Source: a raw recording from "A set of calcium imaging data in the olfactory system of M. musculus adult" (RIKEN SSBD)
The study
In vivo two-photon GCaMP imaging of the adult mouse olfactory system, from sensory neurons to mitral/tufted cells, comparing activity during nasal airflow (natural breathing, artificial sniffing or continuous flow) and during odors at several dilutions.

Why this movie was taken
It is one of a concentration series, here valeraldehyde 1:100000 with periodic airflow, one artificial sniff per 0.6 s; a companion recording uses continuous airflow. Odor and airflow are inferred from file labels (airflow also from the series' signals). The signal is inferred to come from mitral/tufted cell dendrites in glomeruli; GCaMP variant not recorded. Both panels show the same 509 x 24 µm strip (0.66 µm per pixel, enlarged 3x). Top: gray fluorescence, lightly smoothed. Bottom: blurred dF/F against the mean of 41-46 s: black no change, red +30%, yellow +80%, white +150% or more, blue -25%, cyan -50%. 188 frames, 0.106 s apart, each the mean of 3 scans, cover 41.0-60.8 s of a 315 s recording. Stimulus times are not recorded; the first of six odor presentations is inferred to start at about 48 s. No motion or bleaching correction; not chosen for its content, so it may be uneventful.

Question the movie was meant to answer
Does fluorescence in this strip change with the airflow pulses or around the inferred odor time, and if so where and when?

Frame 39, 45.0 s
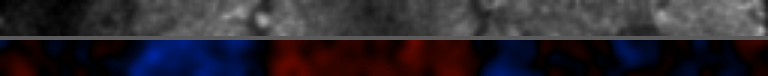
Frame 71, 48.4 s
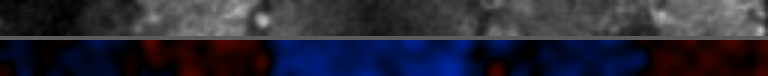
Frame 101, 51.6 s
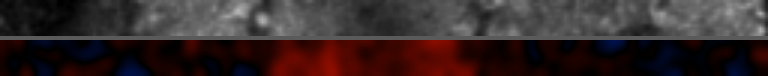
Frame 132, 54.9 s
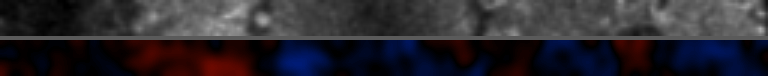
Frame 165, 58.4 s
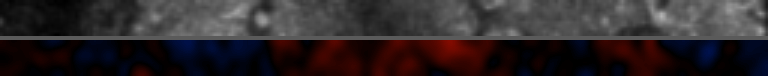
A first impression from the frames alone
The patch's gain goes large, near-normal, suppressed, then grows again, while the middle only runs down. In the kymograph the patch saturates at about 49.0-49.4 s and gives only a faint, roughly ordinary pulse near 50.0 s. It then stays low for about 0.4 s (50.2-50.6 s). The 50.7 s pulse is enlarged, the 51.3 s pulse is larger still (+33% by the notes), and the next (about 51.9 s) is small again. The signal stays raised between the 50.7 and 51.3 s pulses instead of reaching a trough. The middle's pulses decline after 49.9 s. A growing late pulse after suppression is not simple adaptation or GCaMP decay. Post-inhibitory rebound, release of presynaptic inhibition of sensory axons or a second odor wave could produce it. Per the notes, the companion has a late rise at a similar time, so sniff pulses alone are not the cause.

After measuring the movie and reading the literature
One glomerulus dips, then rebounds after odor
In two of two recordings of one mouse smell-center strip, with and without artificial sniffs, one small processing unit fell below its resting brightness after a strong odor response and then brightened again about two seconds after onset, while its neighbor mostly faded.

Not testable here: odor at the naris, odor offset, the other five presentations and any drug block. The cause is untested, and everything below rests on one glomerulus-sized territory in two trials.

Two neighboring territories in this strip respond strongly to the odor. The left one, the reader's patch across a possible cell body, is uniform and about 90 µm wide; the round spot beside it takes no part. Both rise within about 0.02 s of each other near 49.0-49.1 s. The middle gives a second very strong response and then fades over about two seconds. In periodic airflow the left one reaches only +15% at the second odor cycle, falls to -27% at 50.4 s, then brightens in two steps, +28% at 50.7 s and +52% at 51.3 s.

This is not chance sniffing. In 25 ordinary cycles the patch never peaked above 20% or fell below -19%; 15 of 15 sub-blocks move together, and the spot and third region show neither phase. Drift is at most half a pixel. Averaging three scans per frame, smoothing, baseline choice and the excerpt could not produce a dip and rebound confined to one territory.

The companion, in continuous airflow, has no 0.6 s rhythm before odor, yet the same territory dips to -15% at 50.4 s and rises to +44% at 51.1 s. Its curve plus the ordinary sniff rhythm explains 86% of the periodic trace, against 45% if each sniff simply gets its own gain; 0 of 158 other companion segments fit as well. So the pattern is real and sniffs alone do not cause it. A slow odor-evoked wave accounts for most of it, and 'gain' is probably the wrong main word.

Several measurements go against a clean version. Aligning the movies by response onset lowers the fit to 75%. The additive model misses individual pulses, and three pulses exceed all ordinary ones, so some sniff-locked gain may exist. The middle does not only run down: in continuous airflow it has a hump at 50.4-50.7 s, and the right end rises at 50.5-50.95 s, which keeps a second odor wave alive, though the patch is at its lowest then.

Offset or washout response, rebound from inhibition, changed sensory input and a second wave all remain. The nearest paper opened, PMC8059884, shows mixed excitation and suppression mirrored in input; what is left as new is a second excitation after the undershoot in both airflow modes. The source paper could not be opened and may plot it. Averaging all six presentations with measured odor is decisive.

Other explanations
Mechanism weights, all inferred:
1. Post-odor OFF or washout response (about 0.35). For: the middle's very strong responses end by about 50.2 s and the remainder fades by about 52 s. A unit suppressed at one concentration and excited at a lower one would do this; non-monotonic M/T glomeruli are reported (PMC11908152). Against: odor offset unknown.
2. Post-inhibitory rebound or circuit-timed inhibition (about 0.3). For: undershoot below baseline, then rebound, in both movies. Against: nothing here separates it from rival 1.
3. Change in sensory input, including release of presynaptic inhibition or receptor adaptation (about 0.2). For: suppressive M/T calcium nearly always mirrored in glutamate (PMC8059884). Against: GABA-B block changed strength, not timing, of glutamate transients (PMC8578712). Not testable.
4. Second odor wave (about 0.15, raised after recheck). For: the companion's middle has a hump at 50.4-50.7 s, and the right end (x 670-755) rises at 50.5-50.95 s (+28% max, null max 17). Against: the patch is at its minimum then and peaks about 0.4 s later, whereas its first response lags the middle by only about 0.02 s at half rise.
Separate questions:
5. Mainly sniff-by-sniff gain change (about 0.25). For: three pulses larger than all 25 null cycles. Against: gain-only fit 45%, and rebound occurs without sniff pulses.
6. Chance sniffs, drift, bleaching, clipping, frame averaging (<0.03): checks.

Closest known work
Nearest: PMC8059884 (passages read): glutamate onto mouse M/T dendrites. Same: glomeruli with excitation and suppression (biphasic 3.5% of pairs), mirrored in M/T calcium. Differs: passages read report no rebound after suppression and no periodic/continuous airflow comparison. Left as new: a second excitation after the undershoot in one M/T territory, in both airflow modes.
PMC3578271 (passages read): juxtaglomerular cells with true OFF responses whose latency follows odor duration. Same: late excitation. Differs: other cell class, no preceding excitation and undershoot in passages read.
PMC4427114 (passages read): triphasic excitation-inhibition-excitation in moth projection neurons. Same: response shape. Differs: insect, spikes, model.
PMC11908152 (passages read): M/T glomeruli non-monotonic with concentration. Differs: no rebound in passages read.
PMC6397952 (passages read): M/T cells responding to concentration decrements. Differs: spikes, step stimuli.
PMC8578712, PMC6597857, PMC3610170, passages read: GABA-B gain; inhalation-linked suppression; apparent offset responses when sniff bursts occur. PMC12236928 (opened): none of the search words found.

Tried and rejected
Drift, clipping (only frames 78-80 above 5% of pixels), regional brightness change and neuropil spill from the middle: rejected. A local moving structure: rejected, 15 of 15 sub-blocks agree. Averaging: each frame is the mean of 3 scans, about 5.7 frames per sniff, so a peak can be missed by up to half a frame; the 25 null cycles carry the same sampling error. Smoothing and the 4 µm blur are spatial, tiny against 90 µm. The 41-46 s baseline only scales values. The 20 s excerpt cannot create the event but hides five of six presentations. Gain-only: disfavored, not excluded. My first wording, that the middle falls smoothly: withdrawn. The right-end late rise (x 670-755) is not explained; similar spontaneous events occur there. A check was a script error; a check refused.

